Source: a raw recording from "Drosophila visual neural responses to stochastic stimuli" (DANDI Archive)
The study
The authors image neurons of the motion-detection circuit in the optic lobe of living fruit flies during visual stimulation, and manipulate single cell types to ask how the timing of excitatory and inhibitory inputs relates to speed tuning. T4 (light edges) and T5 (dark edges) are direction-selective; T4 receives excitation from Mi1 and Tm3 and inhibition from Mi4 and CT1.

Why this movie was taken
It is one of many recordings across genotypes, made to compare manipulated flies with controls. This female expresses GCaMP6f in T4/T5 (brighter as calcium rises) and tetanus toxin in Mi4, blocking its synaptic output. Left: fluorescence, fixed contrast. Right: dF/F against each pixel's 25th percentile in this clip, -64.9% (black) to +588.4% (white). The clip covers 0 to 59.69 s, the first 780 of 12762 raw frames, 4 averaged per frame (about 0.31 s), assuming 13 Hz. Visual stimuli were used, but their identity and times are not stored. Stripes or uniform flicker are probably stray stimulus light. Frames appear already motion-corrected; 12 raw frames were shifted back, leaving black parts; jumps may remain. Smoothed 1 px, enlarged 2x; scale unknown, orientation uncertain.

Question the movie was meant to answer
With Mi4 output blocked, does T4/T5 calcium change during the session, and if so where and when?

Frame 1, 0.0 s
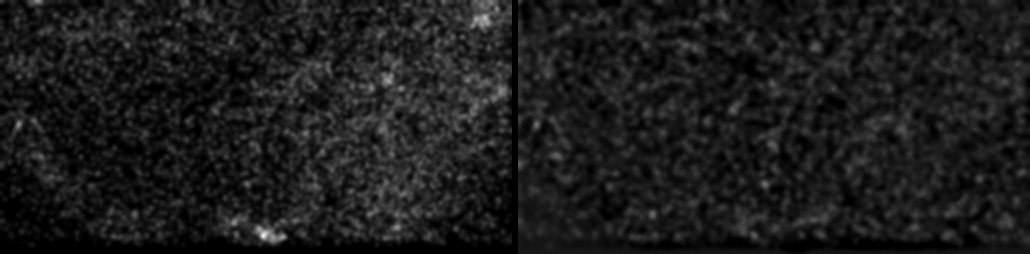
T4 and T5 are the fly's first direction-selective neurons on the light-edge and dark-edge pathways, respectively. T4 dendrites lie in the medulla and T5 dendrites in the lobula; both send axons to the lobula plate, where four layers separate four preferred directions. In T4, excitation from Mi1 and Tm3 arrives between spatially offset inputs, and inhibition from Mi4 and CT1 normally helps shape direction and speed tuning. Here tetanus toxin cleaves synaptobrevin in Mi4, so Mi4 can still respond to light but should release little transmitter. T5 draws on a different set of inputs, so the toxin should affect it less directly, although GCaMP6f labels both types and cannot separate them here.

At the start, the labelled neurons appear to be near resting calcium. The indicator is dim, giving a faint, broad haze of neuropil that is denser on one side, with a few brighter spots at the field's margins that are probably terminals or strongly expressing processes. The dF/F map shows only scattered speckle, in the close-up too, with no layer or cluster of terminals clearly raised; at this light level, photon noise accounts for most of it. Losing Mi4 output has therefore not produced obvious, widespread calcium elevation at this moment, though one frame cannot exclude a raised resting level.

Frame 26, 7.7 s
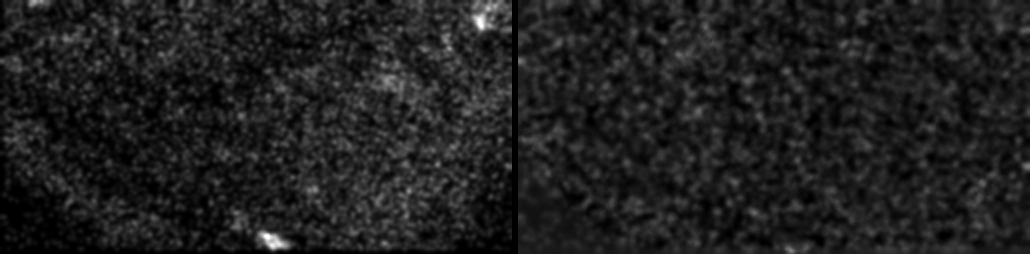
The T4/T5 population is near its resting calcium level for most of these eight seconds, but the dense neuropil starts with a brief, weak rise. At 0.3 to 0.6 s its fluorescence stands about 40% above the level it then holds, and it falls back within roughly half a second, with no matching change in the sparser neuropil. A short calcium response to the scanning laser or the display coming on is a likely cause, though indicator settling under the first illumination is possible. From about 1.5 s the dF/F map is fine speckle that rearranges from frame to frame, and no layer or patch brightens. GCaMP6f signals usually take several hundred milliseconds to fade, so a strong layer-wide motion response should have been visible. The bright marginal spots persist, so they are probably strongly labelled structures rather than activity.

Blocking Mi4 therefore does not make these neurons fire in obvious spontaneous bursts here. Stray light is low and steady after the start, so the display was probably dark and T4 may simply lack excitation. In other work, glutamate released in the dark, attributed to Mi9, keeps chloride channels on T4 open and curtails excitation (PMC8891015). CT1 also remains available.

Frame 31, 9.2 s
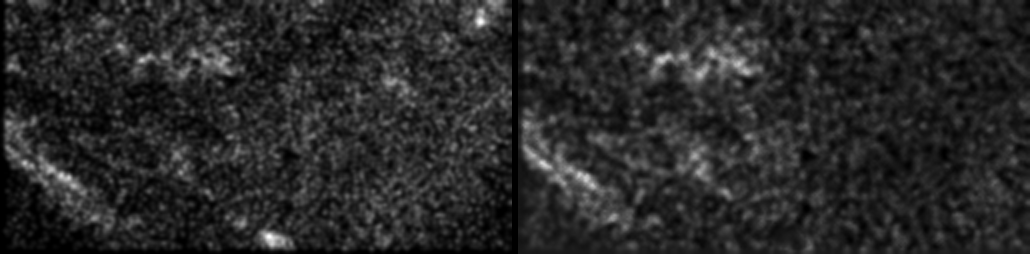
T4/T5 neurons now raise their calcium, the first strong activity in this clip, and only in certain bands. Small patches in one band brighten near 8.3 s. Over the next 0.9 s activity extends along that band toward the middle of the tissue, with the far end strongest at 9.2 s. A second band at the neuropil margin rises mainly from 8.6 to 9.2 s, and a weaker patch between them also brightens. The denser neuropil on the far side stays near rest, and the bright marginal spots do not join in, supporting their reading as structural.

From about 8.3 s a faint, even signal also begins to climb in regions without tissue, as stray light would if the display were brightening. The bout therefore probably answers a light increment, which favours T4, the light-edge pathway, although T5 cannot be excluded. The steady progression along the inner band suggests columns recruited in sequence, as a light edge would do in this retinotopic map, with the separate bands perhaps being different layers. The edge itself is not recorded, so that remains an inference. These neurons can still be driven without Mi4 output.

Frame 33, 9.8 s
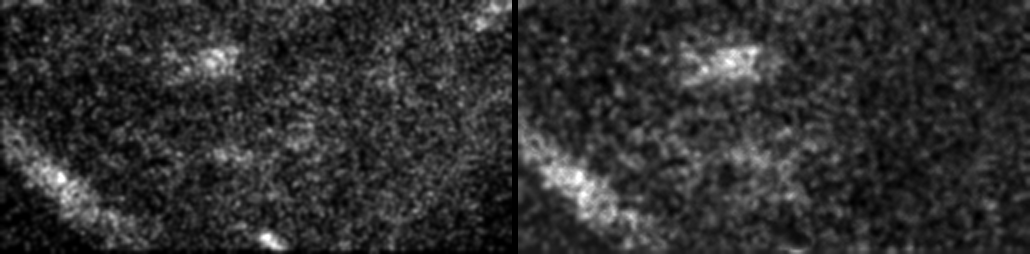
T4/T5 activity strengthens but remains confined to the same bands, and its balance shifts within them. In the inner band, the end that responded first fades by 9.8 s, while the end toward the middle of the tissue brightens at 9.5 s and stays high. The active front barely advances beyond there. The marginal band brightens and thickens along much of its length, still strong at 9.8 s, and the weak patch between them becomes more diffuse and spreads toward the still-quiet dense neuropil.

The early end fading while its neighbours stay active supports columns being recruited in turn, and the fade over about 0.6 s is plausible for GCaMP6f after a brief drive. The broader marginal response may reflect more terminals joining or calcium summing under continued drive; slight tissue movement could add to its apparent width. Stray light keeps rising, so T4 is probably the larger contributor. Its local response can then begin to end without Mi4 release, perhaps because excitation passes or CT1 still inhibits, but some of the signal may be T5.

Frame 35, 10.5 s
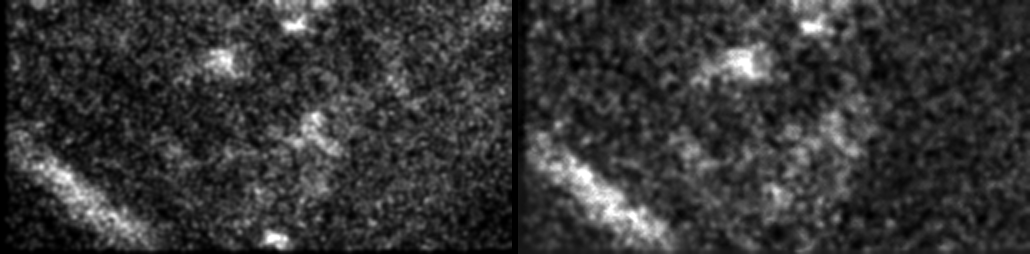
T4/T5 activity now recruits new sites while earlier ones persist. A patch beyond the inner band, at the edge of the imaged area, rises at 10.2 s and is strong by 10.5 s. In the marginal band, calcium climbs toward its lower end by 10.2 s and stays high, while its opposite end levels off. The diffuse response between the bands resolves into small clusters, and those beside the dense neuropil roughly double their signal between 10.2 and 10.5 s, about 2 s after the bout began. Most of that neuropil remains near rest.

The shared drift fits neighbouring columns being driven in turn. The inner band's bright focus, however, has stayed nearly in place since about 9.2 s and sharpened, longer than a single brief edge would predict. Continued or repeated drive, with calcium accumulating in those terminals, is more likely there. Slight in-plane movement cannot explain the new patch, as the structural spot below barely shifts, but a focus change could contribute. Without Mi4 output, responses remain local rather than spreading throughout the neuropil; without a control, that does not show normal tuning.

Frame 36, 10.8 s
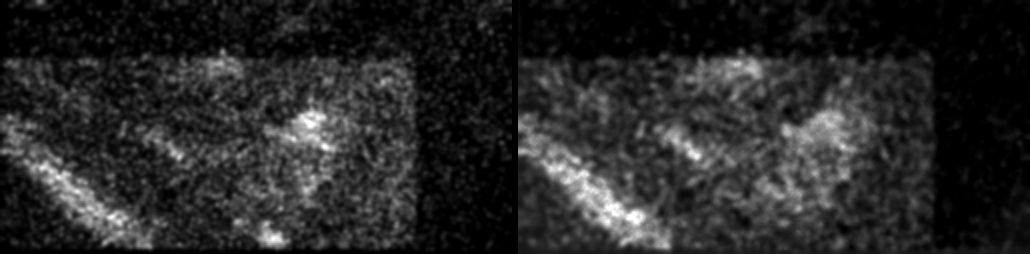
T4/T5 calcium appears to rise further between the two main bands, while the inner band weakens. The clusters beside the dense neuropil merge into a broader response, and a short streak nearer the marginal band sharpens. The marginal band itself stays strongly active, so drive is probably still reaching its terminals or their calcium has not yet cleared. This fits the continuing shift of recruitment toward the dense neuropil.

The tissue, however, also moved substantially, perhaps because the fly or its brain moved. Most of the averaged raw frames were shifted back, so the dark upper and far-side regions are missing data, not silenced neurons. The patch beyond the inner band can no longer be judged. The inner focus is partly cut off, but its remaining portion is also dimmer, so some calcium decay is plausible. The structural spot at the lower edge stays nearly in place, supporting the alignment in plane, but a change in depth could mimic part of the new rise. A lasting response would be stronger evidence.

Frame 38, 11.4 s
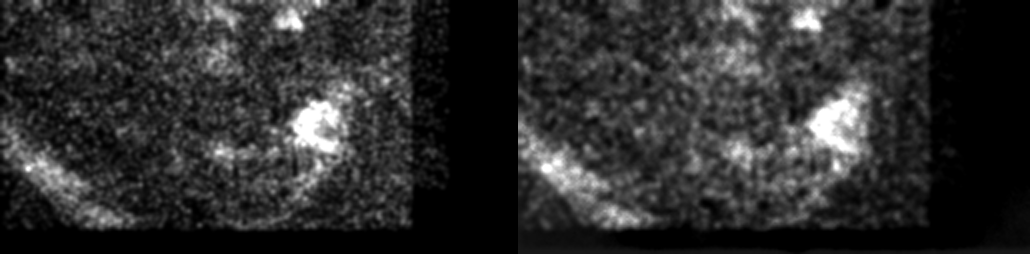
T4/T5 calcium becomes concentrated in the cluster beside the dense neuropil, now the strongest response so far. It brightens sharply by 11.1 s, to about twice its 10.5 s level, and is larger and brighter at 11.4 s, with an arc of weaker activity trailing from it, perhaps a row of neighbouring terminals or their axons. Within that row a focus between the bands brightens at 11.4 s. The cluster's persistence strengthens the case for a real calcium rise and fits recruitment shifting toward this side. Drive is probably continuing there, with calcium summing.

Elsewhere the balance is mixed. The upper stretch of the marginal band reaches its strongest level at 11.1 to 11.4 s, while its middle and lower stretches decline, although the missing strip along the lower edge limits the view there. The returning upper tissue shows the inner focus more diffuse and about a third dimmer, supporting decay. The patch beyond it is bright, so those terminals remained active or were driven again.

The streak near the marginal band fades over about 0.6 s, plausible for GCaMP6f after a brief drive. The tissue is still moving, so depth changes may alter which terminals are sampled and exaggerate the cluster's rise. Strong activity remains local without Mi4 output.

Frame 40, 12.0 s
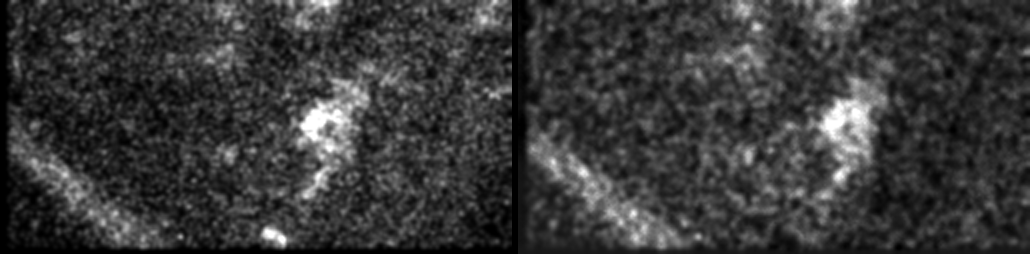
T4/T5 calcium peaks and begins to fall in the cluster beside the dense neuropil. At 11.7 s the cluster is still intense, and activity strengthens in a short tail running from it toward the lower edge. By 12.0 s both are dimmer, although weaker activity extends toward the cluster's opposite end. The activity stays in place as the missing tissue returns and the structural spot reappears near its old position without a matching dF/F rise. That makes a mere focus change a less likely explanation for the cluster's rise.

The side row of weaker clusters mostly fades by 11.7 s, the marginal band is paler and more diffuse, and the patch beyond the inner band also weakens by 12.0 s. Drive is therefore probably ending at most sites, with calcium being pumped out and buffered. The dense neuropil, visible again, is near rest, so recruitment has not visibly swept into it. T4/T5 calcium can start to recover locally without Mi4 release, though no control shows whether that recovery is slowed.

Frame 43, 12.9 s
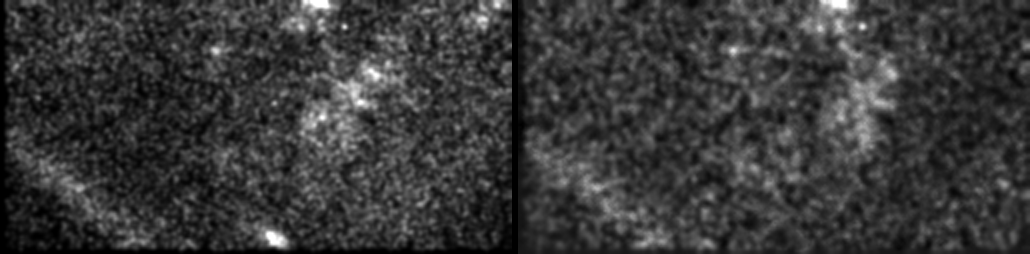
T4/T5 calcium is clearing from the main cluster while activity shifts to its far end. The tail toward the lower edge breaks up first, by 12.3 s, while the core stays intense. The core then falls to about half its peak by 12.6 s and a third by 12.9 s, still clearly active but diffuse. Meanwhile a small focus at the cluster's opposite end, weak at 12.0 s, strengthens at 12.3 s and peaks at 12.6 s; at 12.9 s it has begun to fade and is as prominent as the core. This order suggests drive moving along a row of neighbouring terminals, with extrusion and buffering lowering calcium behind it. The core's halving in about a second is plausible for GCaMP6f once drive stops.

The marginal band fades too, more slowly. The patch at the upper edge, however, stays strong and is brightest at 12.6 s, so its terminals are probably still being driven, though tissue movement at that border could contribute. Stray light has been climbing throughout and is nearly level by now, so responses end as the brightening of the display does. Mi4 release is evidently not required for strong T4/T5 responses to subside.

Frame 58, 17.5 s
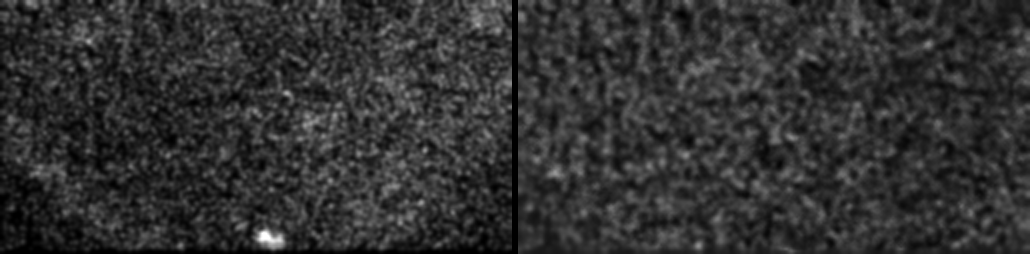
T4/T5 neurons return close to resting calcium over these 4.6 s, ending the first bout of activity. The upper-edge patch keeps about two thirds of its signal at 13.5 s and loses nearly all of it by about 15 s. The cluster beside the dense neuropil shrinks and becomes diffuse by 14.5 s. The marginal band fades more slowly, mainly in its middle stretch, with only traces left by 16.6 s. At 17.5 s the dF/F map is mostly fine speckle, while the lower structural spot stays bright, so loss of focus is an unlikely cause.

Stray light has reached a plateau and stays there, so the display was probably still bright: the neurons fall silent under steady light, as cells that report moving edges rather than brightness should. It also lifts the dF/F map evenly, but a weak remainder in the cluster and marginal band stands above it. The tail of two seconds or more outlasts GCaMP6f decay after a brief event, so weak continued drive or slow clearance of accumulated calcium is probable. These neurons can therefore largely reset without Mi4 release, perhaps helped in T4 by CT1, but without a control, slowed recovery remains possible.

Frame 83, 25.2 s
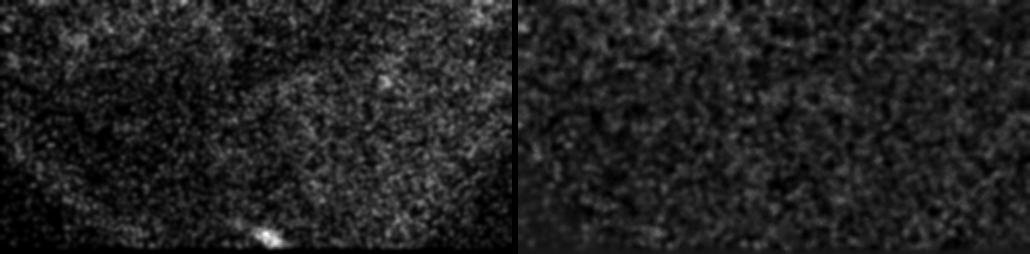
T4/T5 neurons stay near resting calcium for about four more seconds, then a few sites fire as the stray light falls. That light starts to drop near 20.5 s and is back at its initial low by about 25 s, so the display was probably darkening. A patch toward the upper margin and a tight pair of foci deeper in the sparser neuropil appear at 22.2 s, peak at 22.5 and 22.8 s, and have faded by 24.0 s. A second group then takes over: a patch at the upper edge nearer the middle of the tissue peaks at 24.3 s, with a faint arc beside the dense neuropil, and both subside by 25.2 s. The structural spot mostly holds its place, so in-plane movement is unlikely to explain these rises, though a brief focus shift remains possible.

Responses tied to darkening fit T5, the dark-edge pathway, and the order fits a dark edge crossing the retinotopic map; both remain inferences, because stimulus times are not stored. The first sites rise and largely clear within about 2 s and leave no multi-second tail, so blocking Mi4 does not make every response prolonged. The even dimming of the background is falling stray light, not neuronal inhibition.

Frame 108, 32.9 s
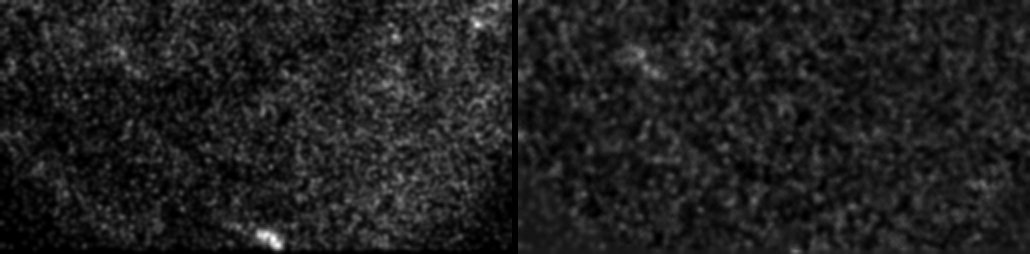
T4/T5 neurons are mostly near resting calcium for about 7 s, with one weak exception, and then a small group becomes active at 32.9 s. As stray light reaches its minimum, the dense neuropil rises diffusely by about a quarter near 26 s and subsides over the next two seconds or so, together with a faint, fading site at the upper margin. No distinct column or terminal stands out in that haze, so it could be a weak response to the preceding darkening or a slight change in depth. From about 28.5 to 32.3 s only shifting speckle remains.

At 32.9 s two adjoining foci form a short streak in the sparser neuropil near the upper margin, with a faint match in raw fluorescence. Their alignment and size exceed the earlier flicker, so they are probably a few neighbouring terminals or a stretch of axon beginning to respond. The structural spot stays nearly in place, arguing against a large in-plane shift, but a small focus change could contribute. The rise is weak and seen at one moment, so persistence or spread would be needed to confirm a new bout. The long quiet again shows that, without Mi4 release, these neurons do not fire continuously.

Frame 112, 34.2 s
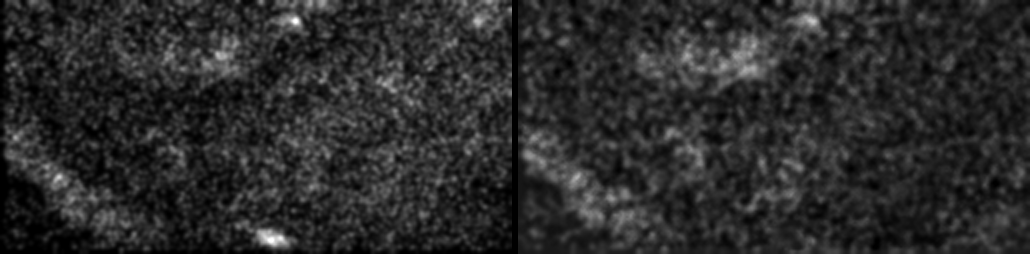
T4/T5 neurons enter a second broad bout of activity, confirming the weak streak at 32.9 s as its beginning. That streak persists while a focus between the bands appears at 33.2 s and strengthens at 33.5 s. By 33.8 s the upper, probably inner, band has filled in toward the middle of the tissue, and its far end is strongest at 34.2 s. The marginal band, barely visible at 33.5 s, rises along its length, and a patch at the upper edge joins at 34.2 s. Meanwhile the middle focus weakens slightly and fainter clusters emerge nearer the dense neuropil, which stays near rest.

The bout resembles the first in its sites and drift, about 25 s after that one began, and stray light again starts to climb with it. Such repetition favours a recurring brightening stimulus crossing the retinotopic map over random firing, and again points to T4 more than T5, though the stimulus itself is not recorded. The nearly fixed structural spot argues against a large in-plane shift. Without Mi4 release, the population can evidently be recruited again in a similar spatial pattern.

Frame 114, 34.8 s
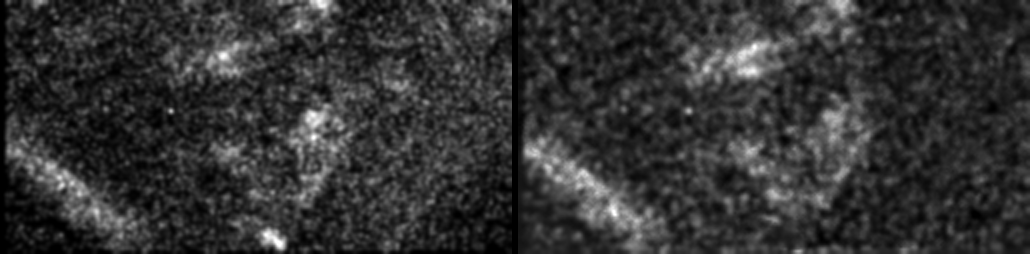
T4/T5 calcium rises further as the second bout recruits the cluster beside the dense neuropil. That cluster, barely visible at 34.2 s, appears at 34.5 s and is brighter at 34.8 s, with a tail toward the lower edge. A weaker row on its marginal side gains too, so the two lines of activity converge near the lower edge, perhaps as neighbouring terminal layers or axons. The inner band tightens around its far end, the marginal band strengthens along its length, and the upper-edge patch broadens.

The sequence again runs toward the dense neuropil, which stays near rest. The cluster joins about 1.5 s after the bout's start, close to the roughly 2 s of the first bout, and both times while the inner band's far end is still strong. Such similar timing fits the same stimulus sweeping the same columns at a similar speed. The structural spot shifts only slightly and no tissue is missing, which strengthens the view that the cluster's first rise was real calcium. Local recruitment is therefore repeatable without Mi4 release.

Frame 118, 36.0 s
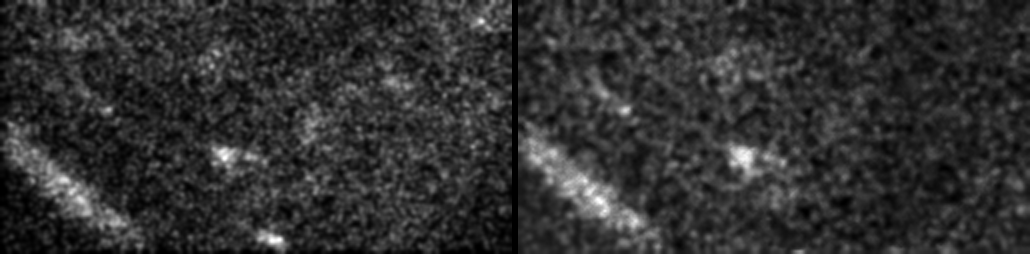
T4/T5 activity now condenses into one focus between the bands as other sites wane. That focus sharpens at 35.1 s within the row already active there, peaks at 35.4 to 35.7 s with a thin process running toward the dense neuropil, and dims by 36.0 s. It is probably a varicosity and its neurite, or a few terminals in one column. Meanwhile the upper-edge patch fades by 35.4 s, the inner band peaks at 35.1 s and is down to about a third by 36.0 s, and the cluster beside the dense neuropil declines over the same period. The marginal band peaks near 35.4 s and stays strong.

The focus peaks only about 0.3 s after the cluster. A focus in the same place also brightened after the cluster in the first bout, though less strongly, so recruitment is not a simple one-way drift toward the dense neuropil; longer drive to some columns could explain it. The structural spot shifts briefly at 35.1 s and returns, so the lasting rises and fades are probably real. A faint new streak on the inner side of the marginal band, emerging at 35.7 s, is clear at 36.0 s. Most sites again fall steeply within about a second without Mi4 release.

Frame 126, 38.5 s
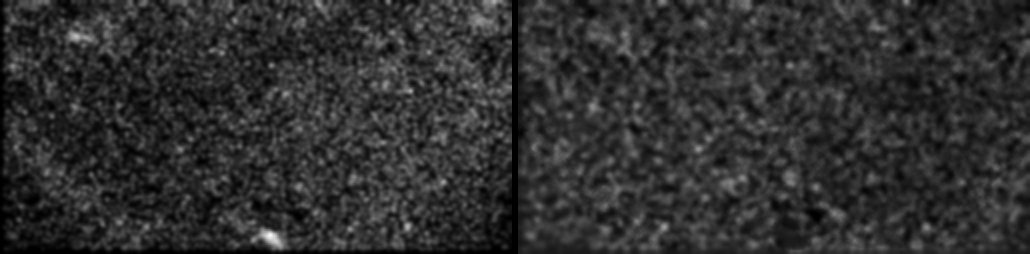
T4/T5 neurons clear the calcium of the second bout and return to near rest by 38.5 s. The marginal band loses signal at its upper end first. By 36.9 s it has broken into patches weighted toward its middle and lower stretches, and only traces remain at 37.5 s. This order suggests drive ended progressively along that row of terminals. The middle focus mostly fades by 36.9 s, with a weak hint at 37.2 s. The streak on the inner side of the marginal band stays bright at 36.3 s, shrinks to a compact focus at 36.6 s and is gone by 37.2 s, confirming brief local activity.

The band's middle stretch falls to a quarter in about 2 s, against about 4 s in the first bout, while its lower end takes nearly 3 s both times. The longer tail there more likely reflected continued drive than clearance permanently slowed by losing Mi4 output. A site near the upper margin, the one that fired near 22.5 s, rises by roughly 60% around 37.2 s; it may be weakly driven or moving slightly in depth. Stray light again settles at a plateau, so these neurons fall silent under steady light. T5 or CT1 could still account for normal-looking termination.

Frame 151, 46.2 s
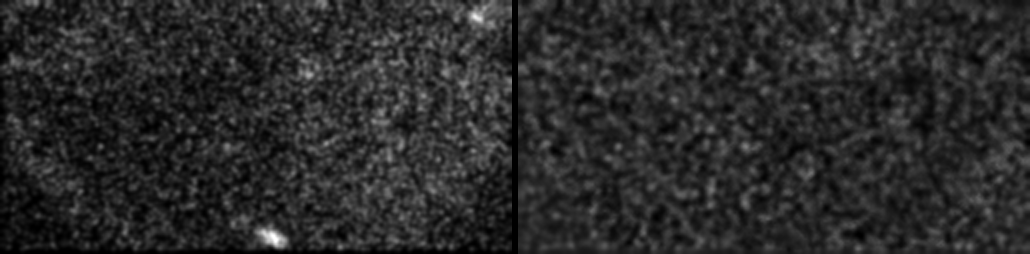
T4/T5 neurons stay near resting calcium for almost eight seconds, with at most a weak rise in the marginal band. Toward its lower end, a faint stretch of that band stands out from the speckle at 39.7 s and is slightly broader at 40.9 s. It is patchy by 42.5 s and indistinct by 46.2 s. Its match in raw fluorescence and persistence over two sampled moments suggest a little residual or renewed drive to those terminals, far below either bout. The raw signal there also reflects resting indicator, however, so a small depth change could contribute.

A spot in the dense neuropil at 40.9 s and one near the upper far margin at 46.2 s brighten in raw fluorescence without a clear dF/F rise, so they are probably labelled structures moving in and out of focus. The quiet again argues against continuous firing without Mi4 release, although responses shorter than the sampling gaps could be missed.

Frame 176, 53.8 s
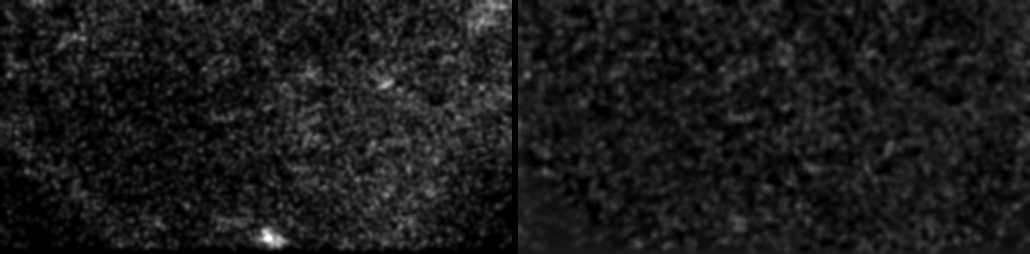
T4/T5 neurons respond weakly and locally as the stray light falls again, from about 45 s to its minimum near 50 s. First, tissue near the upper edge and above the cluster beside the dense neuropil brightens faintly and diffusely, most at 46.8 to 47.4 s. Then a small group of processes near the upper margin of the sparser neuropil peaks at 48.3 s, dips and peaks again at 49.5 s, and is back in the speckle by 52 s. The dense neuropil also rises by about a tenth to a fifth around 48 to 49 s. The lower structural spot hardly moves, though a slow local change in depth could contribute.

The upper-margin site is the one that fired near 22.5 s, also as the light fell. Two responses there in the same phase favour darkening of the display over spontaneous input, and so T5 over T4, though neither is proved. The double peak, lasting over three seconds, suggests repeated drive. The pair of foci that joined last time stays quiet, and the central tissue now leads the upper-margin site instead of following it, so the stimulus direction may have differed. The overall darkening of the dF/F map is the falling stray light, not inhibition. Activity without Mi4 release remains sparse and ends locally.

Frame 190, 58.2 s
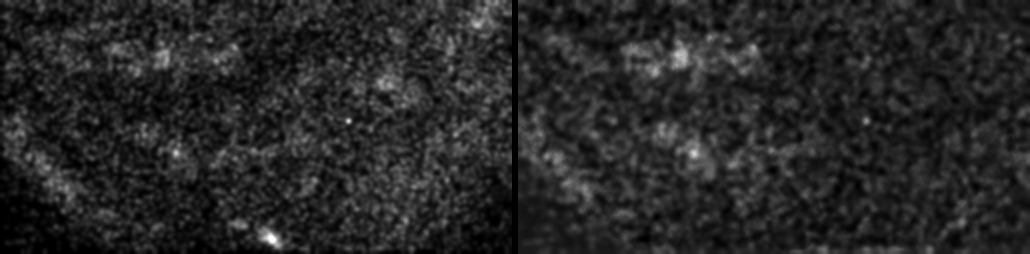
T4/T5 neurons start a third broad bout of activity, after staying near resting calcium through 56.6 s. The inner band begins to rise at 57.2 s, and by 57.5 s several of its foci are strong, with faint activity in the row between the bands. At 58.2 s the inner band has extended toward the middle of the tissue while its early foci pale, the row between the bands has brightened, and the marginal band has risen along part of its length. The cluster beside the dense neuropil has not clearly joined.

The onset comes about 24 to 25 s after the second bout's, matching the earlier interval, and the inner band again leads the marginal band. Stray light also begins to climb with it, as it did at both earlier bouts. This greatly favours a periodic brightening stimulus driving neighbouring columns over spontaneous firing, and makes T4 the likelier main contributor, with T5 not excluded. The lower structural spot stays nearly in place, so a large in-plane shift is unlikely. Without Mi4 release, recruitment remains repeatable and layer-like.

